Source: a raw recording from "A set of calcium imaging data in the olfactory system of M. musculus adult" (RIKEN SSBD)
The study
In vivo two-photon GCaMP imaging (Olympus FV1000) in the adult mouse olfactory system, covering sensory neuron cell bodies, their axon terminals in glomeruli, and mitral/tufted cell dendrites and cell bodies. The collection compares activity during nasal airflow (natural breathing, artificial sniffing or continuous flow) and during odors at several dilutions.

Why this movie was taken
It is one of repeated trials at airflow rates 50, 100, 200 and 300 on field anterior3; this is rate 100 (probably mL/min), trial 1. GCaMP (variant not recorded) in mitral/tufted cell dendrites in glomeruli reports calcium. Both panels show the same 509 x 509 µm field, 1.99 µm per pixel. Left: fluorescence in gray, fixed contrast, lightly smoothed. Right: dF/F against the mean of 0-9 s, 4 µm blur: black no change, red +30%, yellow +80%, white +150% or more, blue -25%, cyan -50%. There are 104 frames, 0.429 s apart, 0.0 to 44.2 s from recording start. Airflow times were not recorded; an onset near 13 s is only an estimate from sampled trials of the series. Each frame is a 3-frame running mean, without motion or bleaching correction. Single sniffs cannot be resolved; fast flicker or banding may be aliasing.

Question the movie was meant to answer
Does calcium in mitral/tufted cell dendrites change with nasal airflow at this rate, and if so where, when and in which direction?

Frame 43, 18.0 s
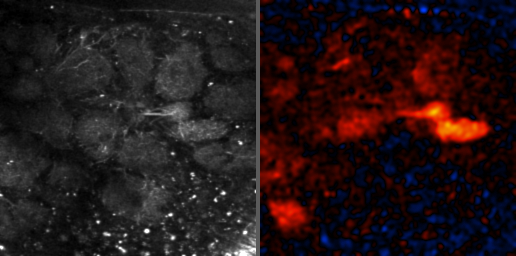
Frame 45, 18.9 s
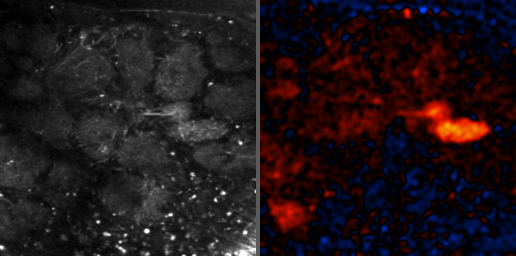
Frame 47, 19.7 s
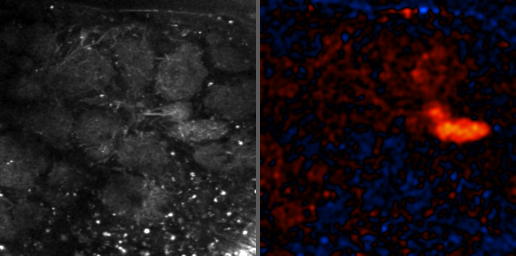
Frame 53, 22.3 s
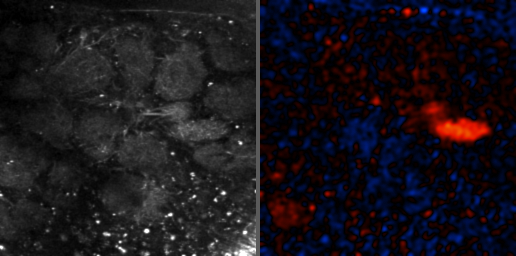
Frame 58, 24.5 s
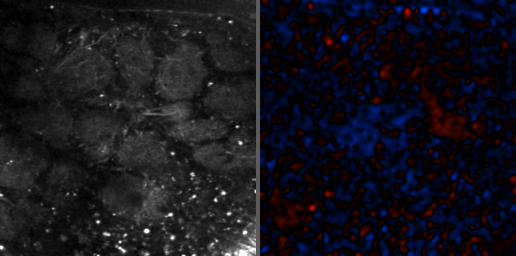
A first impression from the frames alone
One glomerulus stays tonically raised through the presumed airflow, rebounds near 21.5 s, then shuts off quickly. Seen: after the general decline this tuft holds about 35-53%, rises again by 21.5 s, and falls to near rest between 23.6 and 24.9 s. The rebound and the rapid final fall argue against slow clearance or indicator unbinding as the sole cause. Inference: its receptor channel may signal ongoing flow, with little adaptation, while most others signal flow onset.

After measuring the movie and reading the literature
One glomerulus keeps responding at moderate airflow
In one field of the mouse smell centre, one relay unit stays clearly active for about ten seconds at a moderate airflow setting while most neighbours go quiet, but it also goes quiet at the lower setting and the neighbours stay active at higher ones, so it looks more flow-sensitive rather than being a special 'always-on' channel.

The causes could not be tested: there is no valve log, filtered-air control, sensory-axon movie or second field. What follows is what one field shows.

Mitral/tufted dendrites across this field brighten when the presumed airflow begins near 13.2 s. At rate 100 most fall back within a few seconds, but one tuft stays up. The first reader's observation is correct: decoded dF/F is 35-53% from 17 to 21.5 s, with a small rise at 21.5 s, and gone by frame 59. Drift is at most 0.25 px and the outline is stable. The tuft ranks first of 34 regions in 3 of 3 rate-100 trials, in both panels, but it is not alone: 3 to 7 of 34 regions exceed 5 baseline SD.

The other rates change the meaning. At rate 50, 0 of 34 regions hold a plateau, and the target falls from an equally large peak to 2% by 18.9 s. At 200 and 300, 33 of 34 do. So it is not a non-adapting channel among onset detectors. It has the highest sustained response at rate 100 relative to its own rate-300 plateau: 0.36-0.40, first of 29 in 3 of 3 trials, though in 100_4 the runner-up reaches 0.35. A lower threshold is the simplest reading; no rate between 50 and 100 was available to measure one.

Onset peaks change far less than plateaus, but they do change: the median region rises 1.22-fold from 100 to 300, against about 18-fold for the plateau. Indicator saturation could compress the peaks.

The shut-off looks like the stimulus ending. Half-fall is 23.7-24.1 s in the target in 5 of 5 movies with a plateau, and 23.3-24.2 s in 20 of 20 and 29 of 29 sustained regions at 200 and 300. With the rate-50 decay, this excludes slow clearance as the cause of the plateau.

The 21.5 s rebound is probably not slow biology. At 200 and 300 the wobble arrives later in lower scan rows, opposite to a slow signal, in all 18 analysis variants, and resembles a simulated 2 Hz rhythm beating against the 2.33 Hz frame rate. Against this, single-region slopes disagree, and the three rate-100 movies, including this one, have too few rows to test.

Frame averaging and line scanning could produce the rebound, and can only blur the edges; they cannot produce a plateau in one outline. Mechanosensation, trace odor and bulbar inhibition remain open as causes. Flow-graded glomerular responses are already cited (PMC12506969), and the probable source paper, unread, likely plots this series. The onset/sustained split is what I did not find in print.

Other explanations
1. Unique tonic, non-adapting channel (first reader), about 10%. For: rank 1 of 34 at rate 100 in 3 of 3 trials. Against: 0 of 34 sustained at rate 50, 33 of 34 at 200/300.
2. Trace odorant carried by the flow as the cause of the sustained part, about 35% (a cause, compatible with the main account). For: a high-affinity glomerulus would look the same. Against: nothing here; untested.
3. Slow clearance or indicator unbinding, under 5%. Against: at rate 50 the tuft falls from +2.61 at 15.4 s to +0.02 at 18.9 s, and at rate 100 the plateau ends abruptly near 24 s.
4. Bulbar inhibition silences other glomeruli and spares the target, about 20% (a cause). Mixed: 8, 3 and 0 of 34 ROIs are below -2 SD in the plateau window of the three rate-100 trials, so suppression is not consistent. Untested without axon imaging.
5. Motion, focus, bleaching or display artefact, under 2%: drift at most 0.3 px, same ranking in both panels and 3 trials.

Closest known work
Nearest: PMC12506969 (opened at passages): cites airflow rate raising amplitudes in several glomeruli. Same: graded, glomerulus-dependent response. Left as new in what I read: separating the onset from the sustained part, and the ranking of one glomerulus at a middle rate.
PMC13116878 (opened at passages): airflow responses in about 50% of glomeruli with varying amplitude, suggesting receptor-specific mechanosensitivity. Differs: OSN axons, no flow-dependent time course in the passages read.
PMC3027679 (opened at passages): rat mitral cells, deodorized air; 12 of 45 air-sensitive; lower rate at low flow, none different between basal and high. Same: subset sensitivity, saturation with flow. Differs: spikes, no glomerular imaging.
PMC6597857 (opened at passages): clean-air inhalation responses in 22 of 231 superficial tufted and 0 of 89 mitral cells; no flow series.
PMC4585128 (opened at passages): odor habituation over 30 s; differs, odor-driven.
PMC3398873 (opened at passages): sniff frequency and flow rate with odor, rat dye imaging; passages found hold no odorless glomerular time course.

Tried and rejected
Slow clearance/indicator: rejected by rate-50 decay. Unique tonic channel: rejected by 33 of 34 ROIs sustained at 200/300. Flow-independent onset peak, my own first reading: narrowed, since the median rises 1.22-fold from 100 to 300. Slow target-specific rebound: disfavoured by shared wobble at 200/300 and row-dependent phase, but untestable in this movie. Row-phase test inside single ROIs: inconclusive, slopes vary in sign; at rate 100: 7 row bins, p 0.62-0.98, inconclusive. Baseline windows of 200_1: coherence 0.43-0.57, p 0.18 and 0.03. Display saturation as cause of similar onset peaks: unlikely in the left panel (at most 8% of target pixels); the right panel clips at +150% and was not used for peaks. GCaMP saturation cannot be excluded.

